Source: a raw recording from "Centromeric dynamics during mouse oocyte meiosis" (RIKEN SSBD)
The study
The collection holds confocal time-lapses of mouse oocytes in meiosis, about SUMO, PIAS ligases, Sgo2 and PP2A at centromeres, and centromeric cohesion.

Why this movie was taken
It is one of several recordings of oocytes expressing mNeonGreen-PIAS(dn)-Rec8f(nc)-CENP-C, a dominant-negative PIAS tethered to kinetochores through what is, by its name, a non-cleavable Rec8 fragment. A matching set uses a fragment that is, by name, cleavable. Left panel: fluorescence, green for mNeonGreen on the fusion and magenta for H2B-mCherry (chromosomes), as a maximum projection of 10 planes 2.6 µm apart. Right panel: transmitted light, middle plane only. 0.119 µm per pixel, field 30 µm; 145 frames about 5.58 min apart, 0 to 803.2 min. The stage at the first frame and any treatment time are not recorded. Depth is lost in the projection, and objects outside the field or stack are not seen. Whole-field jumps are probably microscope re-centring. Images are smoothed, gamma 0.8, with fixed contrast per channel, so a weak channel may show mostly background. Bleaching is uncorrected; 3 frames are missing and black.

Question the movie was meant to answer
In an oocyte carrying the non-cleavable fusion, how do the chromosomes and the green signal behave over time, and when do any changes occur?

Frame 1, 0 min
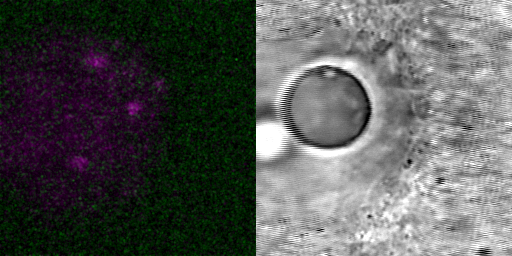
This is a mouse oocyte arrested in prophase I, with its germinal vesicle (nucleus) still intact. In transmitted light, smooth nucleoplasm surrounds a large, dense nucleolus about 10 µm across and gives way to granular cytoplasm. H2B-mCherry fills the same nuclear area faintly, with a few brighter foci that are probably heterochromatin clusters (chromocentres). Individual bivalents cannot be made out, so the chromosomes have not condensed for division.

When such oocytes resume meiosis, CDK1 activation breaks down the nuclear envelope, the nucleolus disassembles, and bivalents condense and align on a spindle over several hours. Separase then cleaves Rec8 cohesin along the arms, separating homologues, while Sgo2-PP2A keeps pericentromeric Rec8 dephosphorylated and uncut, holding sister chromatids together until meiosis II [PMC5612927].

The fusion uses CENP-C to place dominant-negative PIAS at kinetochores, where it should oppose local SUMO ligation. Its Rec8 linker, non-cleavable by name, should keep PIAS(dn) attached even when separase is active; the cleavable version could release it, and so might serve as a separase sensor.

For now, mNeonGreen marks no centromeres. Its weak, grainy signal lies over the cytoplasm and is clearly dimmer over the germinal vesicle, as if the fusion is already made but kept out of the nucleus. Cytoplasmic autofluorescence could contribute to that contrast.

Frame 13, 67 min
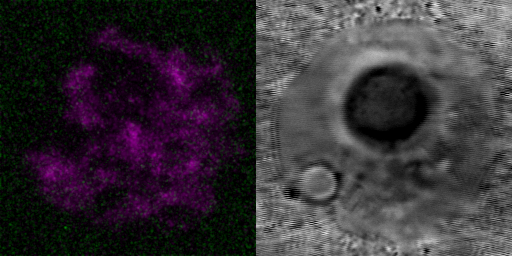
The oocyte is leaving its prophase arrest: its chromatin has begun to condense while the germinal vesicle still looks intact. Until about 33 min, H2B stayed diffuse with discrete chromocentres. By 45 min its outline turned ragged, and by 67 min the chromatin had gathered into brighter clumps and strands separated by dark gaps, including one roughly over the nucleolus.

Rising CDK1 activity, with condensin already in the nucleus, probably drives this compaction. Continued H2B-mCherry expression could add to the brightening, but would not by itself empty the gaps. A smooth zone about 25 µm across still excludes cytoplasmic granules, and the large nucleolus and a smaller spherical body, perhaps a second nucleolus, persist. Envelope breakdown is therefore not evident, although small breaks could escape detection here.

mNeonGreen still marks no centromeres, and it stays dimmer over the germinal vesicle than over the cytoplasm through 67 min. That supports an intact nuclear barrier. CENP-C can bind centromeres before breakdown, so the fusion's absence from them is probably because it is too large to cross the envelope and has not been imported, rather than because it is missing from the oocyte.

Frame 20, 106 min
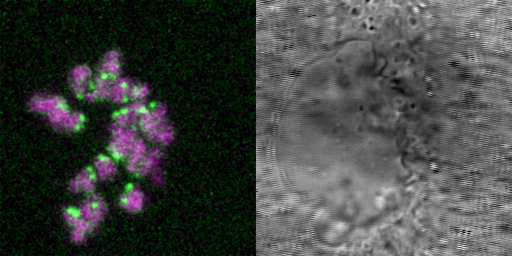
The oocyte has broken down its germinal vesicle and entered prometaphase I. Its large nucleolus shrank and distorted by 73 min and was gone by 78 min, while the smooth nucleoplasmic zone lost its regular outline and granules moved in. mNeonGreen is still dimmer over the nucleus at 73 min, but by 78 min it is nearly even across nucleus and cytoplasm, so the nuclear barrier probably failed in that interval. H2B chromatin, still cloudy at 78 min, then resolved into compact bodies, probably bivalents, some too crowded to separate, gathered in an arc. High CDK1 with condensin probably drives this. The arc borders a granule-free area that could be residual nucleoplasm or an early microtubule mass; no tubulin marker decides.

PIAS(dn) now marks kinetochores: mNeonGreen foci are absent at 78 min, first appear by 84 min and brighten steadily to 106 min, many at chromosome ends, as expected for telocentric mouse chromosomes. Loading directly after the nuclear exclusion ends suggests that cytoplasmic fusion simply gained access to the centromeres, although continued translation or CDK1-enhanced CENP-C binding could contribute to the rise.

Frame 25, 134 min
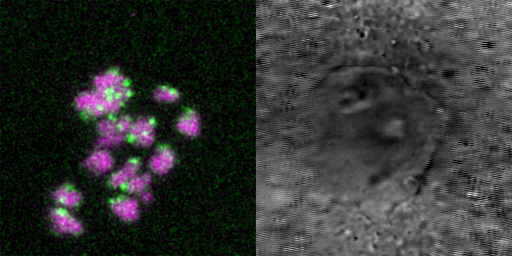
The oocyte is reorganising its chromosomes early in prometaphase I: they leave the crowded arc and spread into discrete, rounder bodies. The arc loosens by 117–123 min, and by 134 min a dozen or so bodies scatter across the former nuclear area, with one cluster still unresolved. Mouse oocytes carry 20 bivalents, so some bodies must overlap or lie out of view. This is separation of neighbouring bivalents, not anaphase.

Continuing condensation and early microtubule pushing or capture probably drive it. At 106–112 min many kinetochores faced the arc's hollow side, as if toward a common centre; by 134 min they point in mixed directions, and no metaphase plate has formed.

The granule-free zone shortens from about 24 to 17 µm but keeps a sharp, partly wrinkled border. That favours residual nucleoplasm, perhaps edged by envelope remnants, although microtubules may be growing inside.

PIAS(dn) finishes loading onto kinetochores: mNeonGreen on the chromosomes peaks at about 117 min, some 35 min after it first appeared, and is about 15% lower by 134 min. Its presence has not prevented these movements.

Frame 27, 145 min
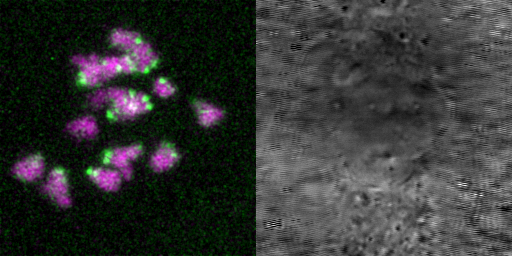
The oocyte is still spreading its bivalents in prometaphase I, now widely enough to suggest that a growing microtubule mass is carrying or pushing them outward. The outlying chromosomes on opposite sides move from roughly 17 to 22 µm apart in 11 min, gaining distance in both intervals. The crowded cluster elongates, splits into lobes and then forms bands, with open space beside them. This relative separation cannot be whole-field drift. In other mouse oocytes, bivalents move onto the outside of a microtubule ball before forming a prometaphase belt; this may be the start of that, but no complete belt or plate is visible.

Some bodies are elongated or tapered with kinetochores at one end, which could reflect early pulling or merely rotation.

The granule-free zone's border stays sharp at 139 min but is faint by 145 min. Envelope remnants may be dispersing, although a focus shift could also hide them.

PIAS(dn) remains on most visible kinetochores; foci missing from a few bodies are probably turned away or out of depth.

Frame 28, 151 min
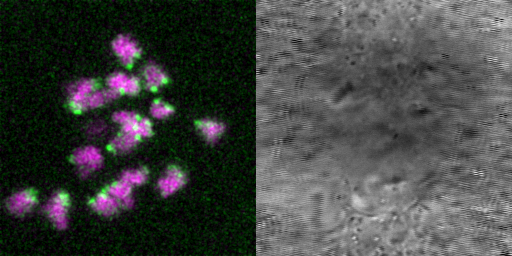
The oocyte continues to resolve its bivalents in prometaphase I, and the crowded upper group finally opens. The bands of 145 min break into four or so bodies, with the topmost now separate from those below. Most other chromosomes shift together by about 2-3 µm, which could be stage drift or movement of the whole assembly, but the topmost body lags behind them, so its separation is real. Microtubule pushing probably continues. However, spreading is slowing or uneven, since the outlying chromosomes gain only about 1-2 µm and two lower bivalents draw together into a short band.

Some bodies carry two kinetochore foci on the same side or on adjacent sides, rather than at opposite ends, as expected before stable bi-orientation. No plate has formed.

PIAS(dn) stays on kinetochores. The isolated body that lacked foci now shows a faint one at its edge, supporting rotation or depth as the reason for its absence. A very dim body beside the central cluster probably lies at the edge of the imaged depth. The granule-free zone's sharp border has not returned, although the focal plane may have changed.

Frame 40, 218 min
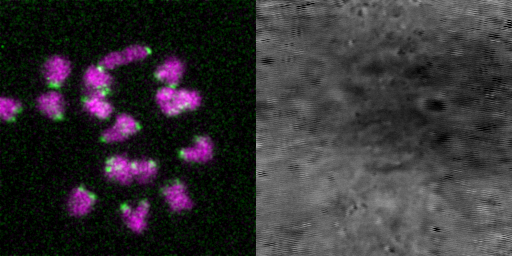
The oocyte is in mid-prometaphase I, with its bivalents now well separated and apparently lodged around a microtubule mass rather than still spreading. Most crowded groups have opened by 173 min; afterwards the assembly stays about 22-25 µm across while inner bivalents keep regrouping. Many outer bivalents point their kinetochores inward and their arms outward. In other mouse oocytes, chromosomes move along the surface of a ball-like early spindle toward its future equator, forming a prometaphase belt [PMC12457643], and chromokinesins push arms out; that probably applies here, but tubulin is unlabelled.

One outer bivalent bends into a U by 184 min and keeps both kinetochores facing inward through 218 min, suggesting it is not stably bi-oriented. An elongated body near the top, about 6 µm long with foci near both ends, may instead be under opposing pull. No plate has formed about 140 min after envelope breakdown, which is not unusual at this stage.

PIAS(dn) still marks kinetochores, but its mNeonGreen signal falls by nearly half between 151 and 218 min while total H2B holds steady. A general loss of depth would dim both, so the fall is probably mNeonGreen bleaching or turnover of the fusion; separase is not expected to be active this early. The body that was very dim at 151 min flickers and is bright from 167 min, as expected of one moving at the edge of the imaged depth.

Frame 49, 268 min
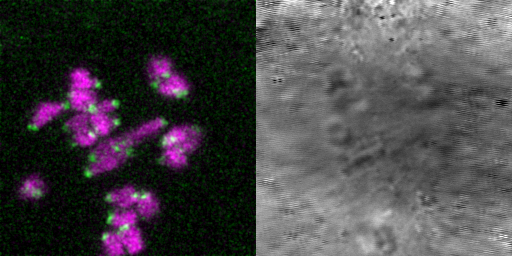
The oocyte appears to be turning its early microtubule mass into a bipolar spindle, because several bivalents are now stretched along a shared axis. A central bivalent with kinetochores near both ends lengthens from about 4.5 µm at 218 min to 5-5.5 µm by 251-257 min, and neighbours align almost parallel to it. Even the outlier on one flank, earlier facing inward, has foci at both ends by 268 min. In transmitted light, fine streaks along this axis become clearer by 245 min, probably spindle fibres, with stretched bivalents outlined among them.

Opposing pulls on homologous kinetochores, resisted by chiasmata and arm cohesion, would explain the stretching. The very long body at 268 min is probably two overlapping bivalents, since it carries at least four foci; no homologues have visibly separated.

Bi-orientation is incomplete: other bivalents remain compact with foci on one side, and groups stay scattered without a plate. PIAS(dn) stays on kinetochores, so its presence does not prevent this stretching.

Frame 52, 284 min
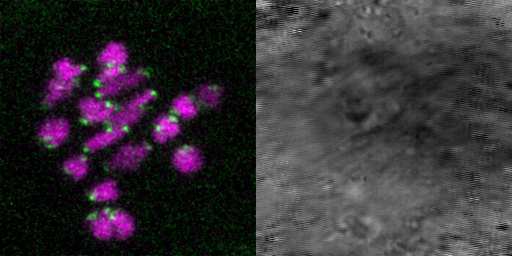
The spindle's bipolar pull is engaging more bivalents: by 284 min at least three, probably four, lie side by side and nearly parallel, with kinetochores near both ends and roughly 5-6 µm from tip to tip. The very long body at 268 min resolves as its bivalents shift past one another. By 273 min one lies free, about 5.4 µm long, and despite renewed overlap at 279 min it is about the same length at 284 min. This supports my overlap reading and suggests sustained tension with homologues still linked, not anaphase.

Transmitted-light streaks along the same axis extend beyond the stretched bivalents, as expected of spindle fibres. The side-by-side stack may be the start of an equatorial belt, but the assembly still spans about 23 µm. Several peripheral bivalents remain round with kinetochores on one side, probably not yet bi-oriented or viewed end-on.

PIAS(dn) persists at kinetochores, including those apparently under tension.

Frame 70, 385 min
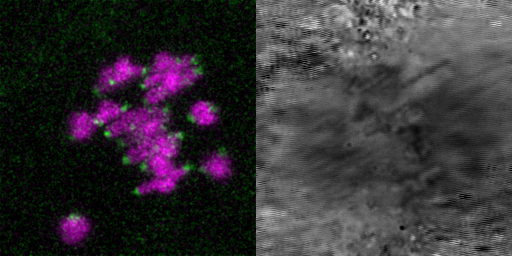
The oocyte is starting to congress its bivalents toward the equator of a bipolar spindle, but the plate is loose and incomplete. By 335-351 min most central bivalents lie nearly parallel, kinetochores at opposite ends. By 385 min many have crowded into a column about 16 µm long, running across that shared axis. Transmitted-light streaks follow the axis through a smooth zone bordered by granules, consistent with a spindle whose poles lie near or beyond the field edges.

Bi-orientation and chromokinesin pushing probably drive congression. A right-flank bivalent appears to move inward between 301 and 335 min, yet compact bivalents still flank the column at 385 min. One lies about 13 µm from its centre, kinetochores facing the assembly, perhaps stranded near a pole.

The roughly 10-µm body at 301 min has several internal foci and later breaks into shorter units, so overlap again explains it. I see no homologue separation about 300 min after envelope breakdown, so there is no sign of separase acting on arm cohesin. PIAS(dn) remains at kinetochores, but its mNeonGreen keeps fading, by roughly 40% since 284 min, with H2B down only about a tenth. Bleaching or fusion turnover probably explains this; a linker built to resist separase could not report separase activity either way.

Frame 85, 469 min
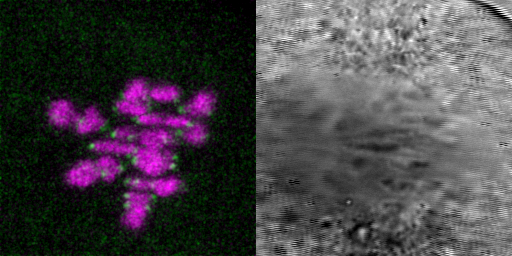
The oocyte brings more bivalents toward the spindle equator but does not hold them in a stable plate. The array is tightest at 424 min, with stretched bivalents packed side by side, then loosens by 441 min. At 469 min unaligned bivalents still flank both sides, the leftmost about 10 µm from the centre. That one moved outward around 441 min and then back, so its attachments are probably still being corrected.

The stranded lower bivalent leaves its flank between 424 and 441 min, and a body appears at the array's lower edge with kinetochores facing the spindle. This is probably the same bivalent after congression.

The spindle fibres turn from oblique to nearly parallel with the field's long axis. The oocyte's edge enters from 441 min while the chromosomes stay central, which could mean spindle migration toward the cortex, or oocyte drift under re-centring.

PIAS(dn) foci persist, though some look fainter by 469 min, perhaps from bleaching or depth. I see no homologue separation about 390 min after breakdown.

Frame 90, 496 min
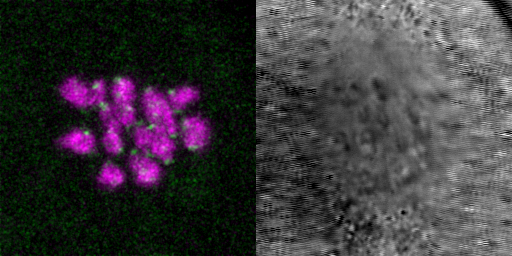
The oocyte is swinging its spindle axis through roughly 70° within about 25 min. The stretched bivalents still lie along the earlier axis at 474 min, tilt by 480, are clearly oblique at 485, and are steep by 491-496 min. The smooth spindle zone and its streaks reorient with them, while the oocyte's edge stays in nearly the same place, so the spindle is turning relative to the cortex. Actin-based forces or unequal pole forces could drive this, but neither is labelled.

The assembly does not turn as a rigid body. The peripheral pair near one flank moves only a little around the centre, so some bivalents are probably weakly attached or are being rearranged as the spindle turns.

By 496 min, the array remains loose, with gaps and outliers instead of a plate. Two compact bodies part at the lower edge between 485 and 491 min. They are probably neighbouring bivalents that overlapped, although isolated homologue separation cannot be excluded. No coordinated anaphase occurs. PIAS(dn) remains at kinetochores without progressive loss.

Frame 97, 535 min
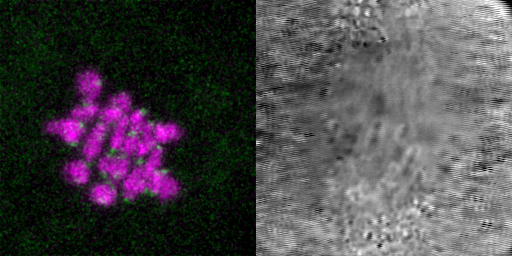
The oocyte keeps turning its meiotic spindle in the same sense as before, but more slowly: about 40° in 39 min, mostly after 513 min. The stretched bivalents and fibre streaks pass through the perpendicular at about 524 min and lean the other way by 535 min, while the cortex barely reorients. Most peripheral bivalents now swing around the centre together, by roughly 30-35°, so my earlier picture of non-rigid turning does not apply here. The upper outlier seems to leave the array, yet stays about 8 µm from its centre, so rotation explains most of its movement.

Central bivalents remain parallel, with kinetochores near both ends, so they are probably bi-oriented. Compact outliers persist on both poleward sides, leaving no tight plate. The two lower bodies that parted stay neighbours, favouring separate bivalents over split homologues.

PIAS(dn) stays at kinetochores. About 450 min after breakdown there is no anaphase; imperfect alignment may be keeping the spindle checkpoint active, but no checkpoint marker tests this.

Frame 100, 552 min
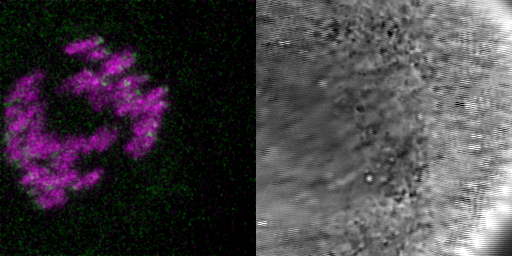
The oocyte has entered anaphase I: between 547 and 552 min its homologous chromosomes split into two groups. Just before, outlying bivalents drew in, and by 547 min nearly all formed one compact array, stretched in parallel. The poleward turn of the spindle axis toward the nearer cortex also continued.

By 552 min the group centres lie about 11 µm apart along that axis, and kinetochores lead on many chromosomes while arms trail inward. One trailing band still reaches into the gap, so separation is incomplete. APC/C has probably been released from checkpoint inhibition, activating separase to cut endogenous arm Rec8. That compaction came just before the split fits my checkpoint idea, without proving it. Onset about 470 min after envelope breakdown is within the usual range for mouse oocytes.

PIAS(dn) foci remain on both groups, though fainter in the one farther from the cortex, perhaps through depth. The fusion has not blocked homologue separation. Retention is what a non-cleavable linker predicts, but it does not prove that the linker resisted separase: foci can also be seen just after anaphase I in oocytes carrying the cleavable version.

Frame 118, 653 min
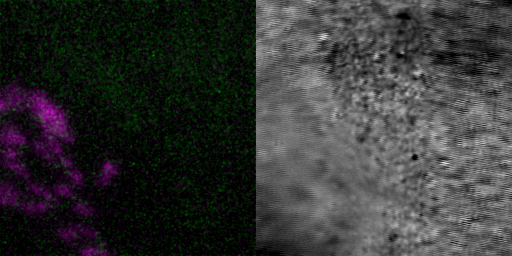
The oocyte finishes separating its homologues, and one daughter chromosome set then clumps and reopens, probably passing from telophase I toward meiosis II. At 569 min a clear gap parts the sets, their centres at least 13 µm apart. An edge-like band now crosses one set, which could reflect polar body extrusion, but no constriction is resolved.

By 580 min only one set remains in view. Followed from frame to frame, it is probably the one that had moved toward the visible cortex, while the other passes out of the field. That position would suggest the future polar body, yet no small cell outline surrounds the set and granular cytoplasm lies beside it, so its identity stays uncertain. It packs into a smooth mass about 12 µm long, partly cut off by the field edge, stays compact through 619 min, breaks into lobes by 636, and by 653 forms a partly hollow array with separate bodies extending beyond it. Renewed CDK1 activity and a forming meiosis II spindle would explain this, although dispersal of polar body chromatin would look similar. The bodies cannot yet be called dyads or single chromatids.

PIAS(dn) marks both sets at 569 min, now more clearly on the set farther from the cortex, supporting depth as the cause of the earlier dimness. A few foci can still be detected on the compact mass at 597–608 min; they weaken by 619 min and are barely resolved at 653. H2B dims too, so depth could explain this without linker cleavage.

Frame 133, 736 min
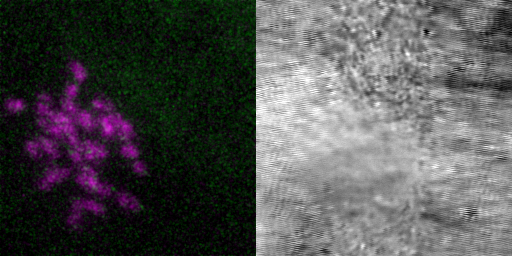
The oocyte's visible chromosome set stays condensed and mobile without forming a metaphase II plate, about 185 min after anaphase I began. The hollow array has filled in by 669 min. It is about 14-16 µm across at 692 min, excluding one outlier, spreads to 20-22 µm by 708, then draws in slightly while staying scattered. By 736 min many compact bodies, mostly about 2 µm wide, are resolved.

Roughly 26-34 bodies can be picked out at different times between 697 and 736 min, where an intact set should hold 20 dyads. The count is approximate, because one lobed dyad could be counted twice, but it raises the possibility that some sisters have already come apart. Single chromatids cannot bi-orient, which would explain the missing plate; slow or disorganised spindle assembly would look similar. A smooth, faintly streaked zone with granular cytoplasm above and below favours a meiosis II spindle region, though a polar body is not excluded.

Faint mNeonGreen grains still overlap several chromosomes, so some PIAS(dn) probably remains. H2B is only beginning to brighten and is still dimmer than at anaphase I, so the set probably lies deep. Depth can therefore still account for the weak foci, although bleaching or fusion loss remain possible.

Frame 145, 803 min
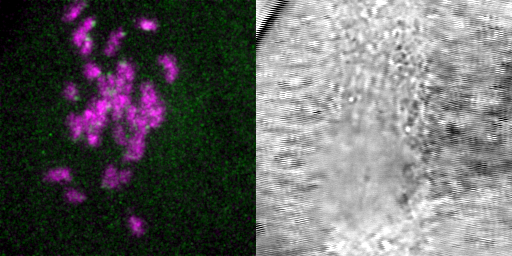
The oocyte still forms no metaphase II plate, about 250 min after anaphase I began, and its visible chromosomes scatter further. They draw together by 759 min, to roughly 13-15 µm across, then spread mainly along one axis to about 26 µm by 803. Around ten bodies now lie outside a loose central cluster, with no division into two groups, so this is not an orderly anaphase II.

Many of these bodies are probably single chromatids. The well-isolated ones mostly hold about 2-4% of the set's H2B signal, centred nearer the 2.5% expected of one chromatid than the 5% of a dyad, and about 30 bodies can be picked out where 20 dyads are expected. Several are short rods with mNeonGreen at one end. Premature loss of sister cohesion would explain this: without Sgo2, mouse oocytes separate homologues correctly but lose sister cohesion in anaphase I and cannot build tension in meiosis II [PMC5612927]. Microtubules would then carry unpaired chromatids toward either pole. Depth affects brightness, and polar body chromatin that reopens remains possible, so this is not settled.

PIAS(dn) foci become clearer again from 781 min as H2B brightens with them, so the set has probably come nearer the objective and depth caused much of the earlier dimming. Some fusion therefore persists well after anaphase I. A non-cleavable linker predicts this, but persistence alone does not show that the linker stayed uncut.

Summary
Oocytes resume meiosis when CDK1 condenses chromosomes and breaks down the germinal vesicle. A spindle then pulls homologous kinetochores apart against arm cohesion until separase cuts Rec8. Here the oocyte began in prophase I, with weak mNeonGreen dimmer over the nucleus than the cytoplasm. It condensed chromatin by 67 min and lost its nucleolus and nuclear barrier at about 73–78 min. Bivalents left a crowded arc and spread, probably around a microtubule mass (134–218 min). From about 251 min, parallel bivalents stretched with kinetochores near both ends, indicating growing bipolar tension. They congressed into a loose, unstable equatorial array (335–469 min). The spindle axis turned between 474 and 547 min, and nearly all bivalents drew together just before homologues separated at 547–552 min. By 569 min the two sets were clearly apart. The one set in view from 580 min clumped, reopened at 636–653 min, and scattered without forming a plate by 803 min. By position it was probably the set nearer the visible cortex, but its streaked, smooth spindle-like zone and lack of a small cell outline suggest the oocyte's own meiosis II set. Its identity stays open.

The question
The movie answers this partly. mNeonGreen foci are absent at 78 min and mark kinetochores by 84 min, directly after nuclear exclusion ends. They peak at about 117 min, then lose roughly half their total signal by 218 min and about 80% by 385 min, while H2B stays roughly constant; bleaching or turnover is likely, long before anaphase. Foci persist through stretching (284 min), alignment (535 min) and anaphase I (552 min), and mark both separated sets at 569 min. They fade by 619–653 min and return from 781 min together with H2B, which points to depth. Some fusion therefore remains at 803 min, and it did not prevent homologue separation. This fits a non-cleavable linker but does not prove it, since two recordings of the cleavable fusion also keep foci just after anaphase I. One cleavable oocyte formed a compact meiosis II array, but so did another non-cleavable one, so single movies cannot establish an effect of PIAS(dn) on the late scattering.

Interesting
1. The remaining set scatters along one axis about 250 min after anaphase I began (759–803 min). About 30 bodies can be picked out where 20 dyads are expected, and isolated ones mostly carry about the H2B of single chromatids. Premature loss of sister cohesion is the likeliest reading; a defective spindle or polar body chromatin could still contribute. I am confident of scattering, less so of its cause or the set's identity. Counting kinetochores in chromosome spreads, with tubulin and membrane markers and control oocytes, would distinguish these.

2. The spindle axis turns by more than 100° (474–535 min) before anaphase, while the nearby cortex barely reorients. It may be positioning itself for polar body extrusion. I am fairly sure of the turn, though projection makes its angle approximate. Labelling tubulin and actin, then inhibiting formin-2 or Arp2/3, would test the driving force.

3. Kinetochore foci appear within about 6 min of mNeonGreen's exclusion from the nucleus ending (78–84 min). The fusion was therefore probably already in the cytoplasm, waiting for access, although autofluorescence could add to the contrast and CENP-C binding may also rise with CDK1 activity. Adding a nuclear localisation signal in prophase-arrested oocytes, and measuring fusion levels, would separate these.

